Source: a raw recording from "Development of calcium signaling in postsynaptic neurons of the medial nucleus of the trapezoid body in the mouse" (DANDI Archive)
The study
Neurons of the medial nucleus of the trapezoid body (MNTB), an auditory brainstem relay, are each driven by a giant glutamatergic synapse, the calyx of Held. The authors imaged calcium in brainstem slices from mice aged one day to three weeks, spanning hearing onset (about day 12), while giving transmitter receptor agonists or trains of electrical stimuli.

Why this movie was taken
It is one of many recordings made to compare calcium signalling across ages and stimuli; it was not selected for its content and may be uneventful. Female mouse, postnatal day 21, electrical stimulation at 100 Hz; the same session has 10 and 50 Hz files. Stimulus times are not stored. Left: widefield GCaMP fluorescence (brighter when calcium rises), fixed contrast, no bleaching or motion correction. Right: dF/F against each pixel's running 40 s median after linear detrending, from -2.2% (black) to +6.6% (white), dark grey meaning no change; slow or sustained changes are suppressed. Paired light and dark edges suggest tissue movement; horizontal bands or uniform shifts may be optical. The clip lasts 192.4 s in 97 frames, about 2 s apart (every second raw frame, 31-223 of 240), binned 4x4. Scale not recorded; the picture may be rotated or mirrored.

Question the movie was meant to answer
Does fluorescence in MNTB cells change during the recording with 100 Hz stimulation at this age, and if so when, where and for how long?

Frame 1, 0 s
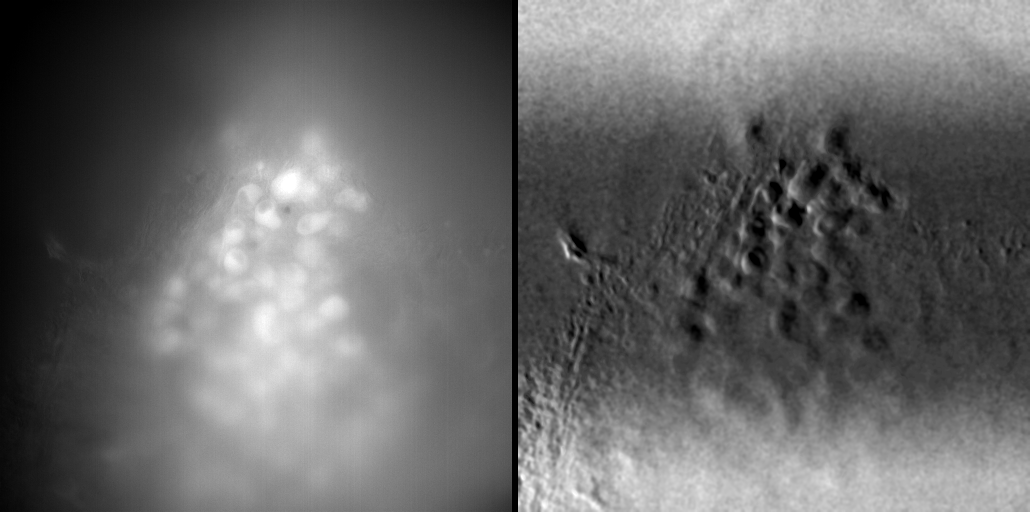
The principal neurons of the MNTB sit here as a cluster of rounded cell bodies. In the mature nucleus, each is driven by one calyx of Held, a giant terminal from a globular bushy cell of the opposite cochlear nucleus. The calyx releases glutamate onto AMPA receptors and fires the neuron almost one-for-one; the neuron in turn sends precisely timed glycinergic inhibition to other auditory nuclei. Spikes open voltage-gated calcium channels, while pumps, exchangers and buffers clear the calcium, so GCaMP reports the balance of entry and removal. At P21, after hearing onset, that clearance and the brief spikes may keep the somatic rise small, and a 100 Hz train tests whether calcium still builds up.

The neurons look to be near baseline, with no soma clearly brightening on its own. Several show a bright rim around a dimmer centre, as expected when GCaMP is kept out of the nucleus; uniformly bright ones may have filled nuclei, high expression or higher resting calcium. Many somata read below their running median, but paired light and dark edges, also along the neighbouring fibre tracts, point to a small tissue shift or focus change. The dark values therefore cannot be taken as a calcium fall.

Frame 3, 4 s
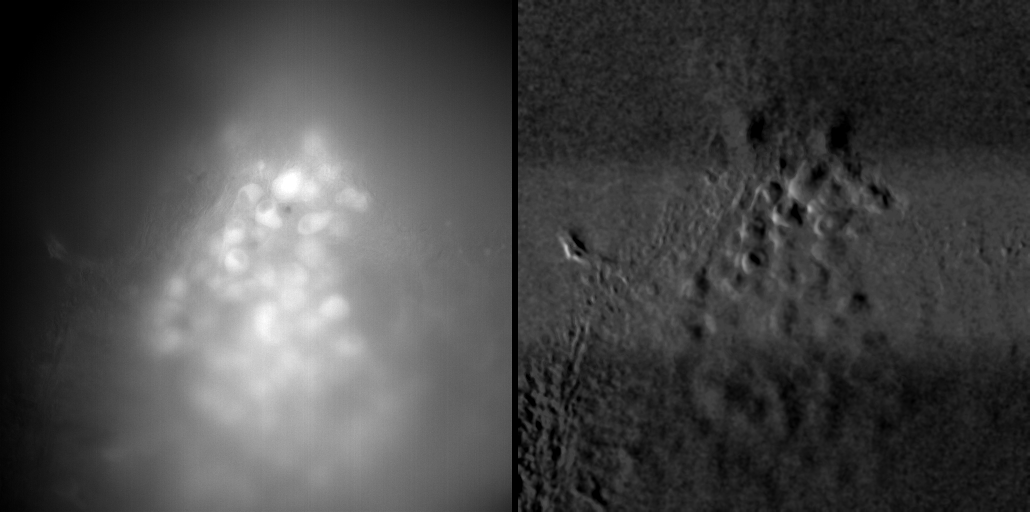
The MNTB neurons show no clear calcium response over these four seconds: the same somata keep the same rims and brightness, and none lights up alone or with its neighbours. Spike-driven entry through voltage-gated channels should raise GCaMP within soma outlines, in the cells whose calyces were recruited. Instead, the large change at 4 s dims straight bands above and below the middle of the nucleus and slightly lifts the band between them, crossing somata, neuropil and cell-poor tissue alike. That is illumination or camera readout, not calcium.

A few somata in the lower part of the cluster look less far below their running median than before. This could be a small calcium rise, but the paired edges persist and the band shift is larger, so I would not call it one. Either the 100 Hz train has not begun, or any somatic rise is too small to separate from these artefacts.

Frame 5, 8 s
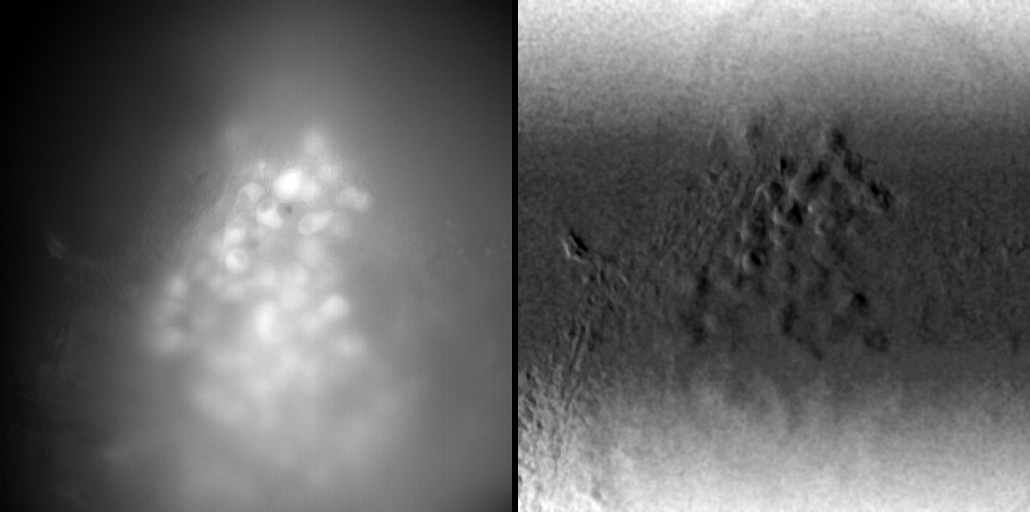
The MNTB neurons still show no calcium response that can be told apart from the background. Their rims and relative brightness hold through 6 s, and at 8 s no soma brightens beyond the tissue around it. The abrupt lift at 8 s is greatest at the two far edges of the field, where few or no sharp cell bodies lie, and absent across the nucleus. Synaptically driven calcium should do the reverse, rising in principal neurons whose calyces were recruited and sparing cell-poor tissue. The lift is therefore most likely illumination or readout, and the deep, blurred somata at the lower end of the nucleus seem simply to be carried up with it.

The lower-cluster somata that I thought might be rising at 4 s are as dark against their surroundings as they were then, so no rise has developed in them. The paired edges persist but weaken, while the whole tissue, cluster and isolated structure alike, creeps steadily sideways. A small somatic rise could be hidden here, but nothing yet indicates that the train has driven one.

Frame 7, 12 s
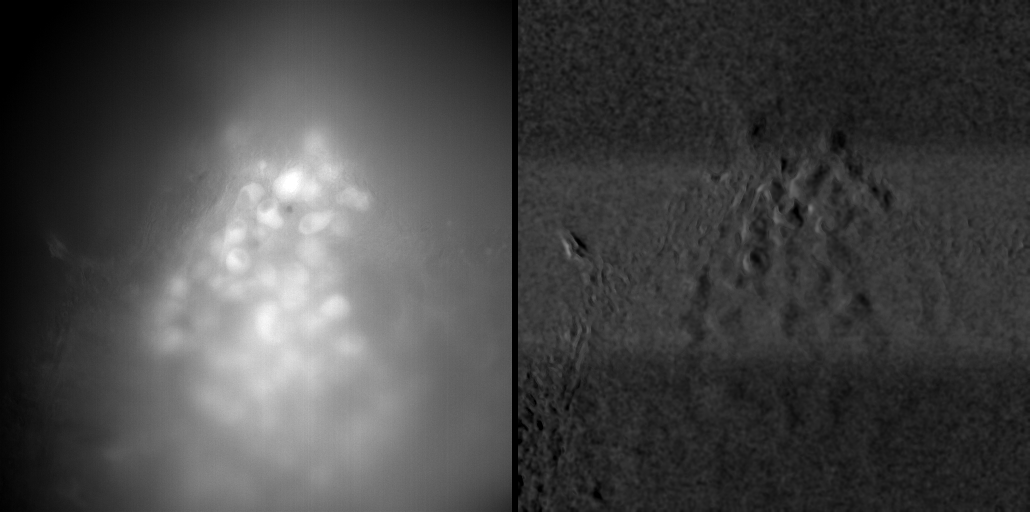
The MNTB neurons still show no calcium response that stands apart from the optical changes. The lift at the far edges of the field weakens by 10 s and has reversed by 12 s, when the outer bands are darker than the nucleus, as at 4 s. Calcium clearance would dim individual somata at their own rates, but here cell-poor tissue and blurred deep somata fall together across straight boundaries, so this is not recovery from a spike train.

The sharper somata keep their rims and brightness throughout. Their apparent darkness against the surroundings is fading a little with each frame, whichever way the bands swing, and the paired edges on somata, fibre tracts and the isolated structure weaken with it, to about half their strength at 0 s. Calcium entry would not soften edges on fibres outside the nucleus. A slow, steady sideways creep of the slice explains the trend better, because the running baseline comes to follow the moving tissue. A small or brief somatic transient could still be missed at this 2 s sampling.

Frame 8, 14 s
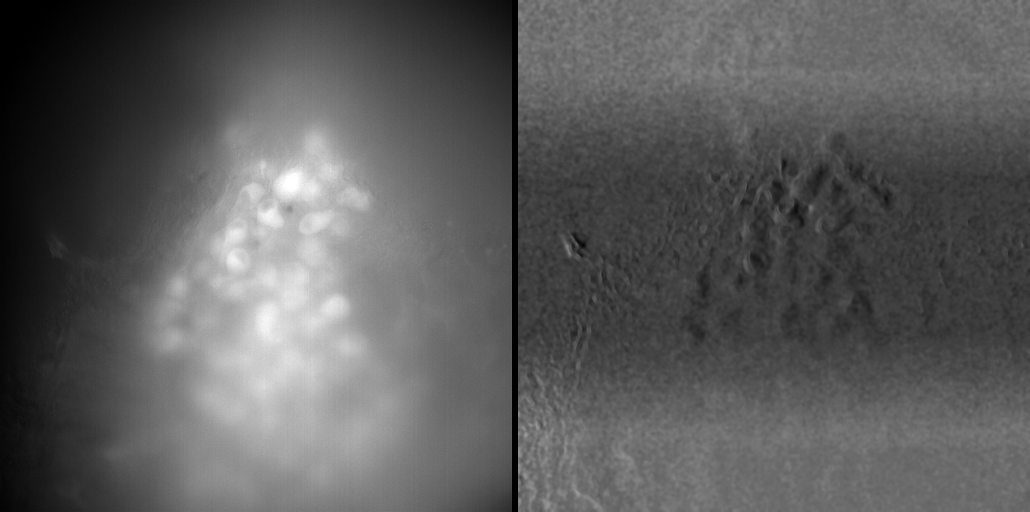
The MNTB neurons again show no calcium rise that can be separated from the optics. Between 12 and 14 s the far edges of the field brighten while the strip crossing the nucleus stays almost unchanged, reversing the previous pattern and resembling 8 s in a weaker form. Deep blurred somata and cell-poor tissue rise together at the lower edge, and the sharp, synaptically driven somata gain nothing over the neuropil beside them, which is the opposite of what recruited calyces should produce. The back-and-forth within a few seconds also fits neither a sustained train response nor its clearance.

The one soma-sized difference is at the upper tip of the cluster, where two blurred cells that were darker than their surroundings now stand out only about half as much. A small calcium rise is possible, but they lie where the band changes steeply, and the paired edges on neighbouring somata are fading too, so the slow shift of the slice or a focus change is more likely. The difference would need to persist independently of the bands to count as a response.

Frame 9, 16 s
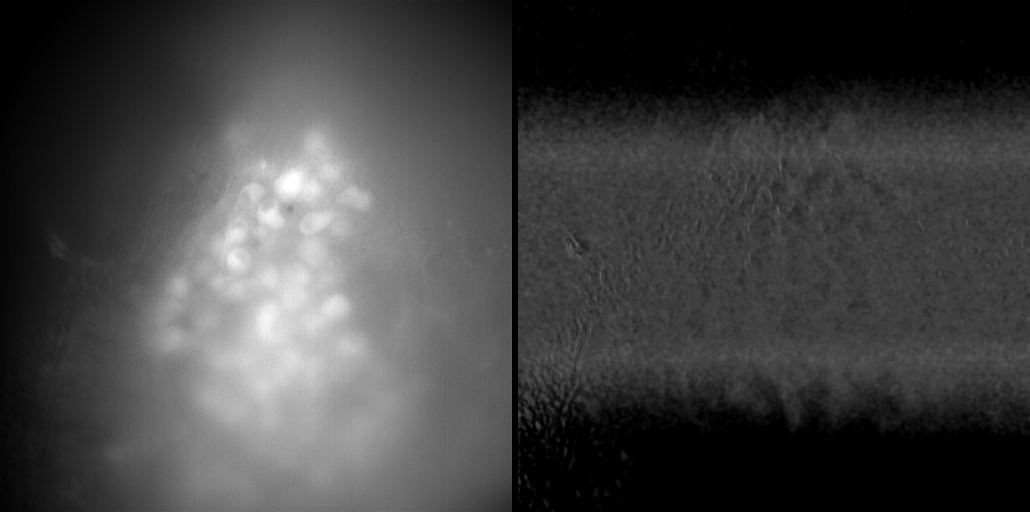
The principal neurons still show no calcium rise that I can separate from the optics. Across the cluster, somata now almost match the neuropil, completing a gradual fade of the darkness they carried from the first frames. Calyx-driven entry would lift them above their surroundings, but none stands out as a bright soma-shaped patch, and their rims look unchanged in the raw fluorescence.

The far edges fall below the display floor at the same moment, in cell-poor and deep tissue alike. A calcium fall cannot explain such straight, field-wide loss. Brighter deep tissue at the lower end of the nucleus resists the drop, leaving pale fingers, and the two upper-tip cells also look slightly paler than their surroundings. An offset change would do this, because it alters bright pixels proportionally less, so those cells still give no evidence of calcium entry.

The paired edges on the somata thin as well. The slice has not stopped: it still creeps sideways at about the same rate, but its position now lies close to its own running median, which by itself removes the somatic darkening. A small synchronous calcium rise remains possible but would have to persist as the bands reverse.

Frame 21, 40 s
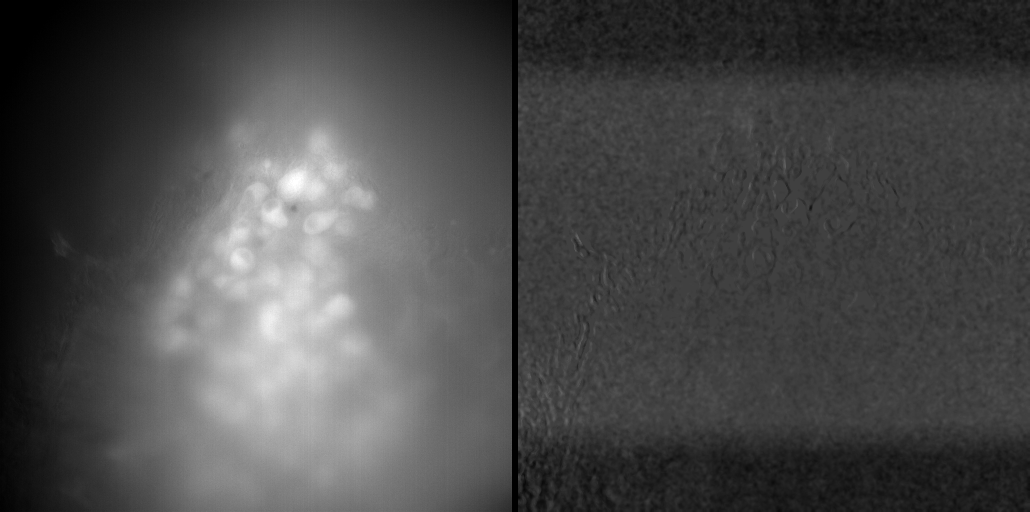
The principal neurons show no spike-train response between 16 and 40 s. Strong calyceal drive should lift the sharp somata as filled patches and let them fall again as pumps and exchangers clear the calcium. Instead they stay level with the neuropil and are marked only by thin edges, with rims preserved in raw GCaMP fluorescence. Meanwhile the outer bands swing from dark (20-24 s) to bright (28 s), dark (32 s), bright (36 s) and mildly dark (40 s), too repeatedly and too uniformly across cell-poor tissue to be cellular calcium.

The somatic darkening stays away through these reversals, so it did not depend on the bands. The slice has meanwhile crept further sideways at a steady pace, by about a seventh of a soma width since 16 s; steady movement keeps each cell near its own running median, so the view looks calm although the tissue is not still.

At the upper tip, both blurred cells are paler than their neighbours at 20-26 s, by about half a percent, and nearly level by 36-40 s. The bands can account for some of this up to 24 s but less clearly at 26 s. A small, slow calcium rise is possible, but drift or defocus is likelier because the sharper neighbours do not join in.

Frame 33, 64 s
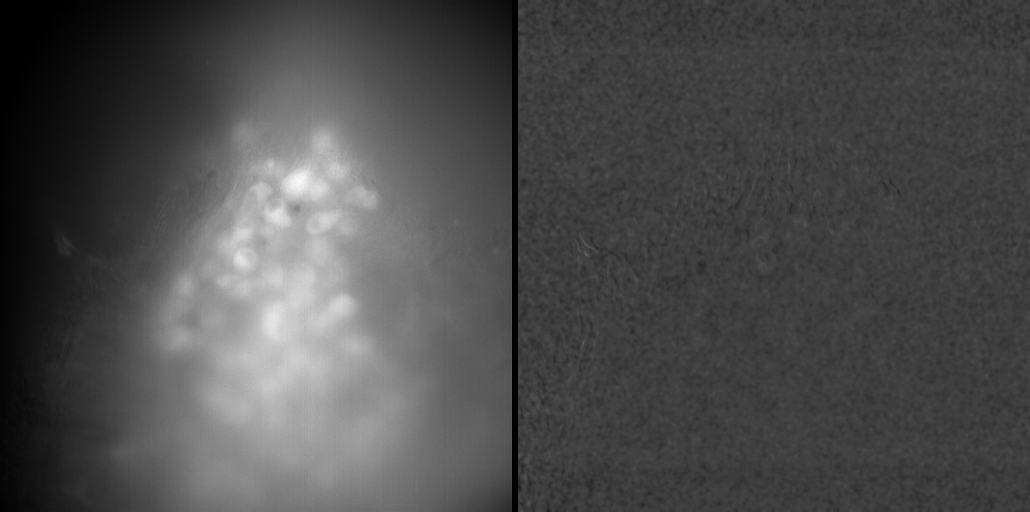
The principal neurons remain near baseline from 40 to 64 s, with no sign that a calyx-driven train has loaded them with calcium. The deepest outer-band loss, at 56 s, spans cell-poor tissue and has recovered by 60 s without any change in somata, so it is again optical. At 60 and 64 s the field is almost flat and the paired edges are faint, making this the clearest view so far: a brief rise of a few percent filling several somata should stand out, and none does. A smaller, very brief or sustained rise could still be missed.

The two upper-tip cells stay level with their neighbours, so their earlier paleness did not develop into a lasting calcium rise. At 64 s the ring-shaped neuron on the cluster's flank looks faintly pale and a spot beside it faintly dark, but the ring was already outlined by edges and the cluster is still creeping sideways, so movement is likelier. Probably stimulation falls outside this interval, or rapid clearance and brief spikes keep the rise below detection.

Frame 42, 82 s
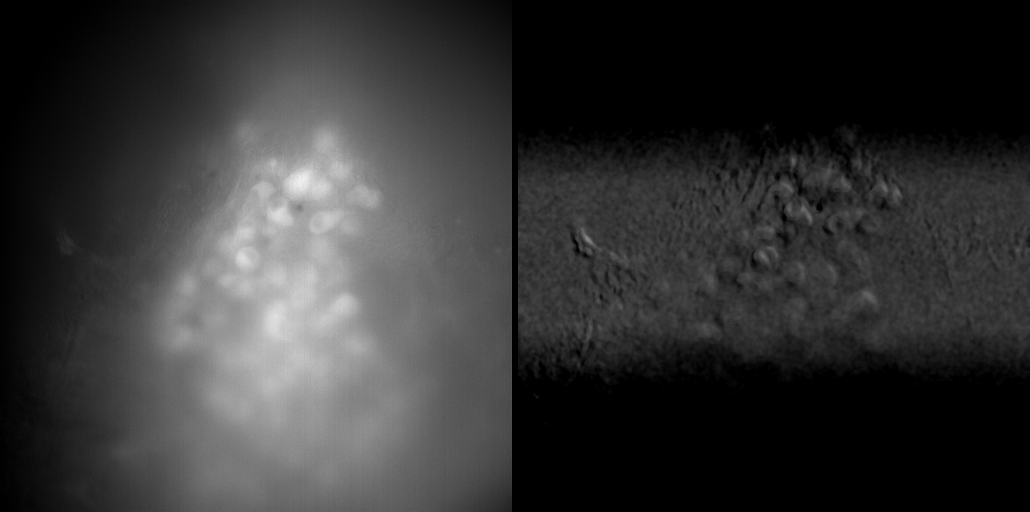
The principal neurons still give no clear spike-train response; from about 72 s the continuing movement of the slice becomes visible again against the baseline. Paired edges sharpen on somata, fibre tracts and the isolated structure outside the nucleus together, growing through 76 and 80 s to their strongest at 82 s. The raw cluster had been creeping sideways all along; it slowed near 60 s, then went on, now with a slight turn. Because the baseline is the median of frames on both sides, the edges show how far each frame lies from its neighbours in time, not when the slice began to move. Each soma is lighter on the side it moves toward and darker on the side it leaves. The ring-shaped neuron shows this clearly, supporting movement as the cause of its paleness at 64 s.

Several lower-cluster somata also look faintly filled by 82 s. A small calcium rise from calyceal drive is possible, but these cells emerge gradually alongside the edges. At 80 and 82 s the outer bands also fall below the display floor and advance over deep and cell-poor tissue, so an optical offset that spares bright cells proportionally could add to the effect. The paleness would need to outlast both changes to suggest calcium loading.

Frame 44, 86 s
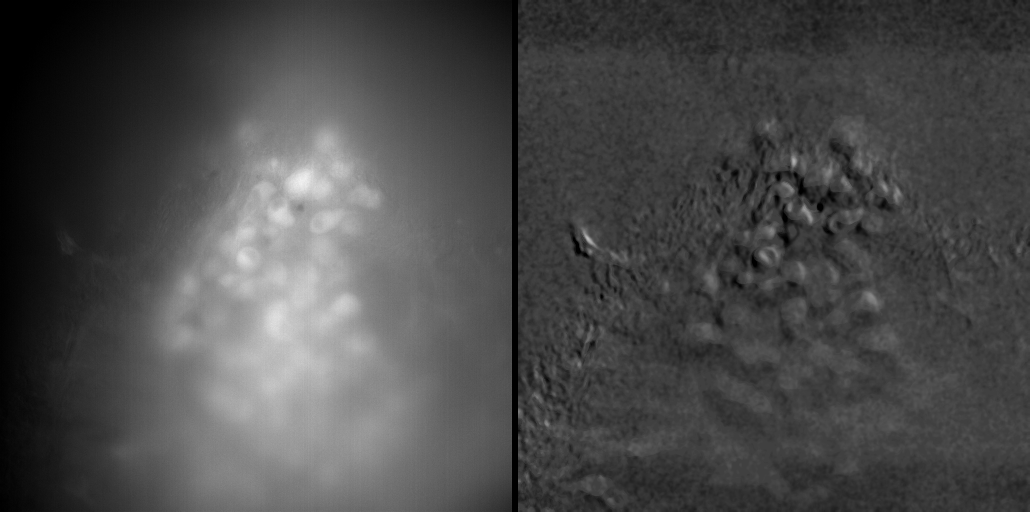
The principal neurons still show no response that requires calyx-driven calcium entry. The slice remains displaced, and that displacement accounts for most of what is seen. The outer-band loss has recovered by 84 s, yet the faint paleness of several lower-cluster somata survives and is slightly clearer at 86 s, so my suggestion that the optical offset contributed to it now looks weak.

Movement is not excluded, because the edges are at least as strong as at 82 s. Most pale somata carry a dark border on the side they left, and the same pairing marks fibre tracts and the isolated structure outside the nucleus. Even the deep, blurred tissue is now mottled pale and dark, as a sideways or focal shift of soft-edged cells would produce.

A few blurred cells on the lower flank and at the upper tip look more filled than edged. A small calcium rise there is possible, but it grew over several frames without an abrupt shared onset, which fits drift better than a 100 Hz train.

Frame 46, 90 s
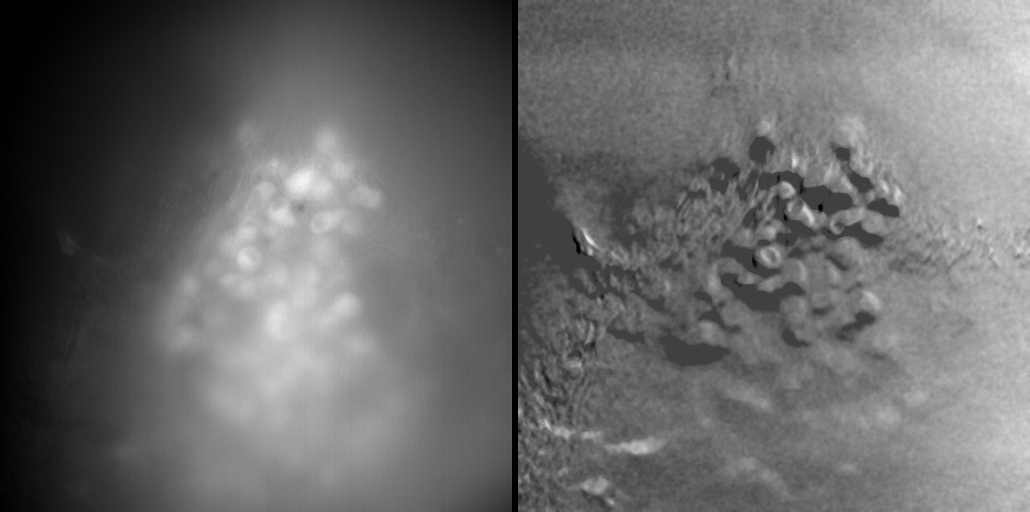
The tissue brightens abruptly between 88 and 90 s, the first change here with the sharp onset a 100 Hz train might produce, but the somata do not lead it. The raw fluorescence rises as a smooth slope across the field, by nearly 4% in the cell-poor tissue on one flank and by about 1% at the opposite side, with no cell outlines in it. Within the cluster, somata and the neuropil around them gain the same 1.6%. Principal neurons fired by their calyces should stand above only scattered light. The onset could still mark the train: three other 100 Hz recordings also brighten abruptly part-way through, with somata and surroundings rising about equally. The source could be stray light or, possibly, calcium in axons and out-of-focus cells; this frame does not tell them apart.

The somata now stand out pale against flat gaps, but those noiseless patches read exactly no change because the current value is itself the running median there. The contrast is therefore not selective somatic loading. The slice also remains displaced, with edges on somata and fibre tracts already stronger at 88 s. Whether individual somata hold or lose brightness next will be the better test.

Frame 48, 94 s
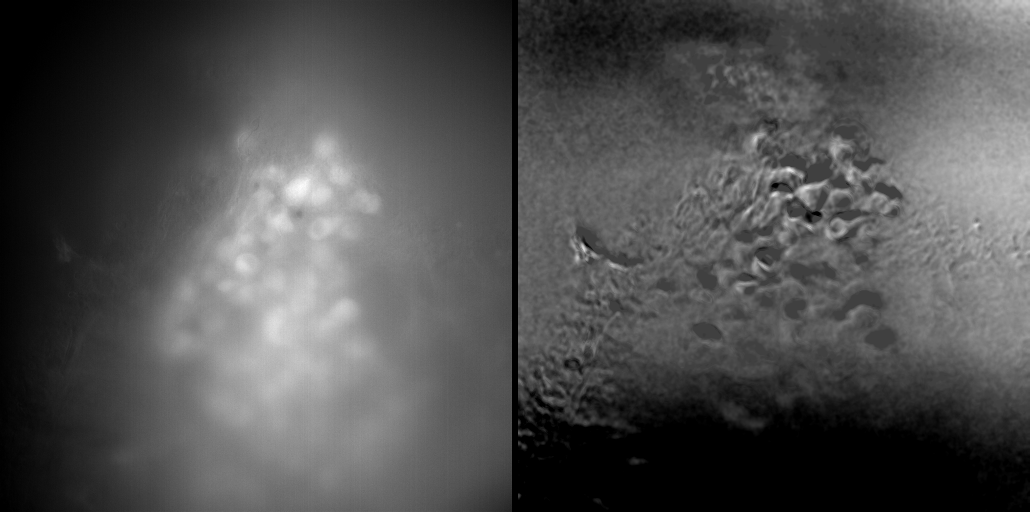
The principal neurons fail the test set at 90 s: the pale filling of the lower-flank somata is gone by 92 s, and no soma holds a rise of its own. Clearance of calyx-driven calcium could dim cells this fast, but it would leave them in place. Instead the slice jumps. The whole cluster, including the ring-shaped neuron, is displaced at 92 s and further at 94 s, by about a fifth of a soma width in all and roughly at right angles to its earlier creep, and the light and dark edges on somata and fibres change orientation accordingly. Fine mottling also strengthens above the nucleus, suggesting a focal shift too. The earlier paleness was most likely displacement.

The cell-poor tissue on one flank stays bright through 94 s, so the 90 s step was not a single-frame flash there. The lower outer band meanwhile drops below the display floor across deep tissue, another optical swing. Brightening that precedes a jolt of the tissue by one frame could mean that stimulation began near 90 s and disturbed the slice or the light path, but without a soma-led rise it does not show that these neurons fired. Flat patches and edges could still hide a small response.

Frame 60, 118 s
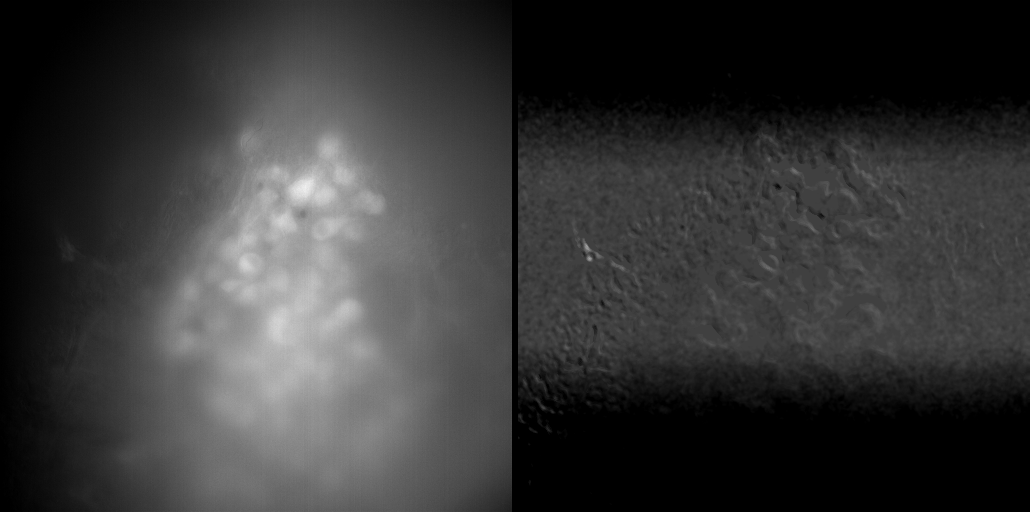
The principal neurons show bright patches that could pass for a calcium transient, strongest at 96-98 s and fading over about 16 s, but slice movement explains them. By 96 s the jolt that began at 92 s has carried the cluster about 0.4 of a soma width. Nearly every pale soma has an equally strong dark border on the opposite side, and the isolated structure outside the nucleus shows the same pairing. Pumps and exchangers clearing calcium would dim the somata, but would not also erase these dark borders, which fade in step through 102-110 s and are nearly gone by 114 s. The slice itself had recovered only about a third of the jolt by then, so the fading mostly reflects the running baseline coming to match the new position, not cells recovering.

The central somata look fuller than mere edges at 98 s, but when the tissue is aligned they gain no more than the neuropil around them. One blurred upper-tip cell does stay about 1% brighter relative to its surroundings through 118 s; a change that does not decay fits altered focus better than a transient. The flank brightening from 90 s drops sharply by 96 s and is gone by about 102 s, without a soma-led response. The outer bands go dark at 110 and 118 s but not at 114 s, again optical.

